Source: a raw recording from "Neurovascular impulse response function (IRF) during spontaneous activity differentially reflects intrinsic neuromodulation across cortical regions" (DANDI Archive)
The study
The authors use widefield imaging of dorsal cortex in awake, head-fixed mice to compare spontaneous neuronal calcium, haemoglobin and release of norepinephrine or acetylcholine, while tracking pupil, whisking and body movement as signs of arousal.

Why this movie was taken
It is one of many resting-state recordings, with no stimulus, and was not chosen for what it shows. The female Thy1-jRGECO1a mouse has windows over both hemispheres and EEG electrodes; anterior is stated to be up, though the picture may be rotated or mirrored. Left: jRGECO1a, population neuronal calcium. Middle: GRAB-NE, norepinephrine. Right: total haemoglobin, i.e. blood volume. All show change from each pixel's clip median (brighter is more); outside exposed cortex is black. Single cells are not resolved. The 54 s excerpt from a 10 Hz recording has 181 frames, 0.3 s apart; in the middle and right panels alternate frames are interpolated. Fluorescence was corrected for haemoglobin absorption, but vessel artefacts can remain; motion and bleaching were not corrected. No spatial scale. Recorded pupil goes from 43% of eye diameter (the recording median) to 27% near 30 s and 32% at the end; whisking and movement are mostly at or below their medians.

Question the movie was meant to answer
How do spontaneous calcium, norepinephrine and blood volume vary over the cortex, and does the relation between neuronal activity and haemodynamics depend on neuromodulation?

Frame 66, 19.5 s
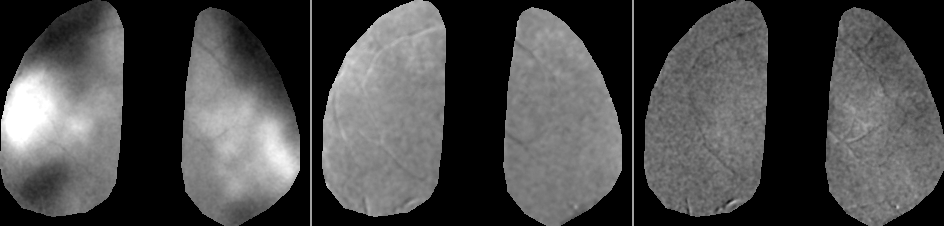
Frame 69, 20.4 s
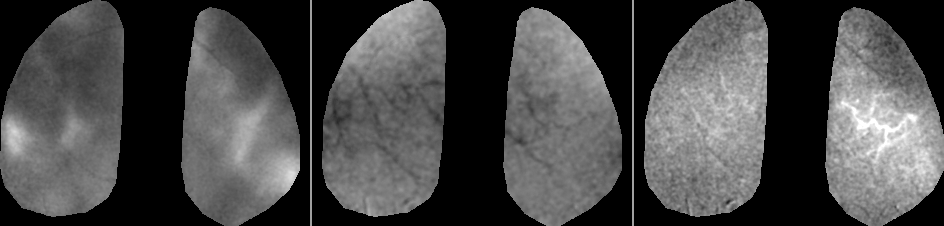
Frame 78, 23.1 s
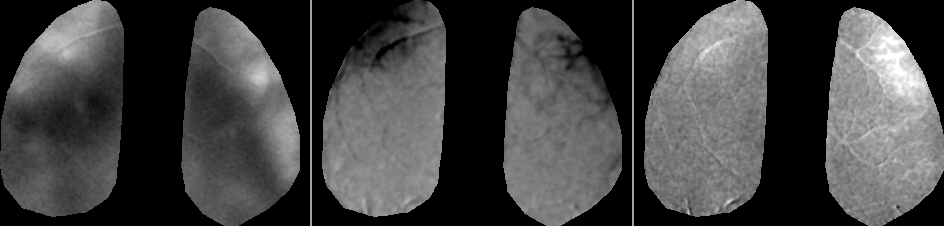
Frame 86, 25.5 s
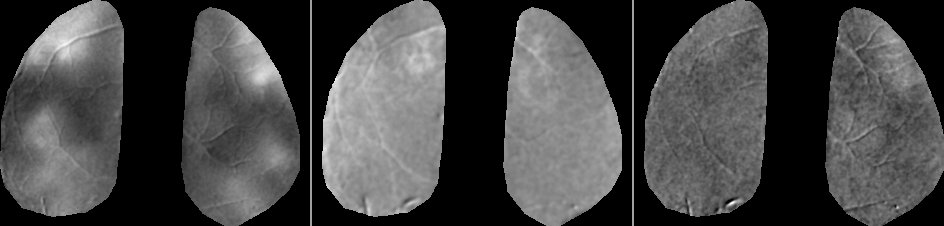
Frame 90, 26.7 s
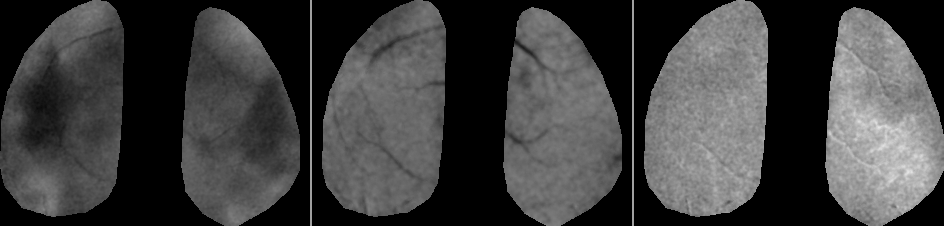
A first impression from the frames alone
Near-repeat calcium patterns at 19.5, 29.1 and 38.1–38.4 s are followed by very different arterial responses. Seen: calcium at 19.5 and 29.1 s is strikingly alike, with an intense lateral flare on one side, a posterolateral flare on the other and silent frontolateral cortex on both. The flare at 38.1–38.4 s involves much the same posterolateral region. The arterial tree stands out strongly at 20.4–21.6 s and 39.3–39.9 s. After 29.1 s blood volume is nearly featureless at 30.6 s, and the same tree is darker than its median at 31.2 s. This is a within-animal comparison of similar neuronal patterns with different haemodynamic output, close to what the study asks. GRAB-NE is intermediate at both 19.5 and 29.1 s, so its level at the flare does not obviously sort responders from non-responders. Inference: the difference could come from pupil-linked state (smallest pupil near 30 s), prior vascular tone, flare duration (19.5–20.1 s was sustained) or summation of earlier flares.

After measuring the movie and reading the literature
The supposedly missing blood response is present
Two bursts of brain activity that look alike in one snapshot were both followed by a rise in blood volume, smaller after the second burst on one side only, and the reason for that difference could not be settled from this one-minute clip.

The claim was that a calcium pattern which recurred three times drove the arteries twice and failed once. The failure did not happen. After the 29.1 s flare, blood volume rises in 3 of 3 regions measured and peaks at 30.0 s; the frames cited, 30.6 and 31.2 s, fall after the peak. In the left hemisphere the three rises are equal (1.22, 1.15, 1.08 uM). In the right hemisphere the middle one is smaller (1.50 against 2.07 and 2.21 uM), so a difference of degree remains on one side.

The calcium likeness is real in single frames (19.5 vs 29.1 s, r=0.86), but it does not last. Over 2.4 s, 29.1 s correlates 0.35 and -0.07 with the other two events. The right flare at 29.1 s stays above half peak for two frames instead of four, with 1.6 against 7.0 and 6.6 %.s of calcium. The left likeness is partly flattered by display clipping (42% and 34% of pixels).

It is tempting to say that the briefer flare explains the smaller response. The tests do not establish this. With each event held out, a linear kernel predicts 29.1 s adequately, and observed rises equal or exceed prediction in 6 of 6 comparisons. That answers the original claim: no missing response needs explaining. But the same kernels under-predict the rises at 26.1 and 38.1 s, by up to 2.2 and 4.1 SD, and the within-clip one puts 38.1 s below 29.1 s in the right flare. A flare at 26.1 s, as brief as that at 29.1 s, gave a 2.06 uM rise. On the left, very different calcium integrals gave equal rises. Across five clips, more integrated calcium went with the larger rise in 84 of 129 overlapping look-alike pairs but in 13 of 26 independent ones, which is chance.

Ongoing large-scale vascular fluctuation is a strong rival: 98% of pixels rose around 29 s, starting too early to be due to the flare alone. Such fluctuation is known in awake mice (PMC4922613). Pupil was equally small at 29 and 39 s. GRAB was alike before 19.5 and 29.1 s, but lowest before the strong 38.1 s response, so neither state variable is excluded by so few events.

Delayed, smoothed coupling of calcium to HbT is established with these signals (PMC10592480), and the source abstract asks the same general question; the full text was unavailable. Seen: a present, weaker right-sided response. Untested: its cause. Nothing new is shown.

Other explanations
1. Prior tone or ongoing global vascular fluctuation. For: trough at 28.8 s, rise in 98% of pixels, onset by 29.4 s, and large rises at 26.1 s (100% of pixels) and 38.1 s not predicted from calcium. Against prior trough alone: 26.1 s starts from a similar trough. As main cause about 35%; not directly tested. The rise-vs-baseline correlation is circular and not used.
2. Pupil-linked state. Against: pupil is 27-28% of eye diameter from about 28 to 44 s (metadata), so the smallest right-sided response (29 s) and the largest (39 s) share it. Three events cannot exclude it. About 6%.
3. NE level. Pre-flare GRAB, right flare, 0.74/0.57/0.58/-0.52% at 19.5/26.1/29.1/38.1 s: it does not separate 19.5 or 26.1 from 29.1 s, though 38.1 s, a strong response, has the lowest value. dGRAB vs dRise is mixed over movies (0.06, 0.32, 0.23, -0.07, 0.62). GRAB mirrors HbT here (global r -0.78) but in other clips r is -0.63, -0.46, 0.09, -0.18, and -0.26 with the mutant sensor, so residual blood absorption is suspected, not shown. About 6%.
4. Genuine change of neurovascular gain between matched flares. About 8%; see novel case.

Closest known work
PMC10592480 (opened, passages), nearest: widefield Thy1-jRGECO1a with HbT in awake mice; neural events are followed by HbT increases, consistent with convolution by a gamma-shaped response. Same signals and principle; the passages read show no matched-pattern pairs.
PMC9235295 (opened, passages): blood-volume signal follows firing smoothed by a haemodynamic response function; held-out r about 0.49 in spontaneous activity, so imperfect prediction is usual; ultrasound and probes.
PMC4922613 (opened, passages): large global, pupil-related haemodynamic fluctuations that vary from trial to trial; visual stimulation, no calcium.
PMC7758068, PMC10923894 (abstracts only): arousal state and noradrenergic modulation.
Left as new: nothing demonstrated.

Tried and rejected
Withdrawn as support: overlapping map-matched pairs, mean rho 0.42 (0 of 200 shifts as large), because pairs share events; single-movie shift tests pass in 3 of 5 (p 0.000, 0.370, 0.000, 0.265, 0.035) and independent pairs give 13 of 26, with peak height 15 of 26. 
Per-ROI kernels: cross-validated R2 -0.11 to 0.02. Cross-movie kernel, median block r: 0.51 main, 0.06 same mouse, 0.27, 0.63, 0.13 others. Same-mouse kernel predicts nearly equal right rises (0.30/0.35/0.34) and fails. Largest held-out residuals: 26.1 s up to 2.2 SD, 38.1 s up to 4.1 SD, 29.1 s up to 1.3 SD with the pooled and cross-movie kernels, 1.5 SD with per-ROI kernels, and 1.7 SD at 30.0 s on the left with the same-mouse kernel, all three of these on the side of more blood than predicted. 
Peaks in the main clip, n=14: rise vs calcium peak rho 0.62, p=0.018; vs integral 0.28, n.s.; vs GRAB 0.39, n.s.; this speaks against integral as the driver. 
A check failed (syntax) and gave nothing. Not run: motion measurement, full 600 s recording, pupil regression (2 s bins only).
Could processing have made it? The original claim, partly yes: sparse still frames skipped the 30.0 s peak, and each pixel's median sets what looks darker than its median. Real HbT samples come every 0.6 s, calcium every 0.3 s from 10 Hz, so peaks and durations are coarse; clipping flatters the left-sided likeness. Small motion is visible as embossed vessels.

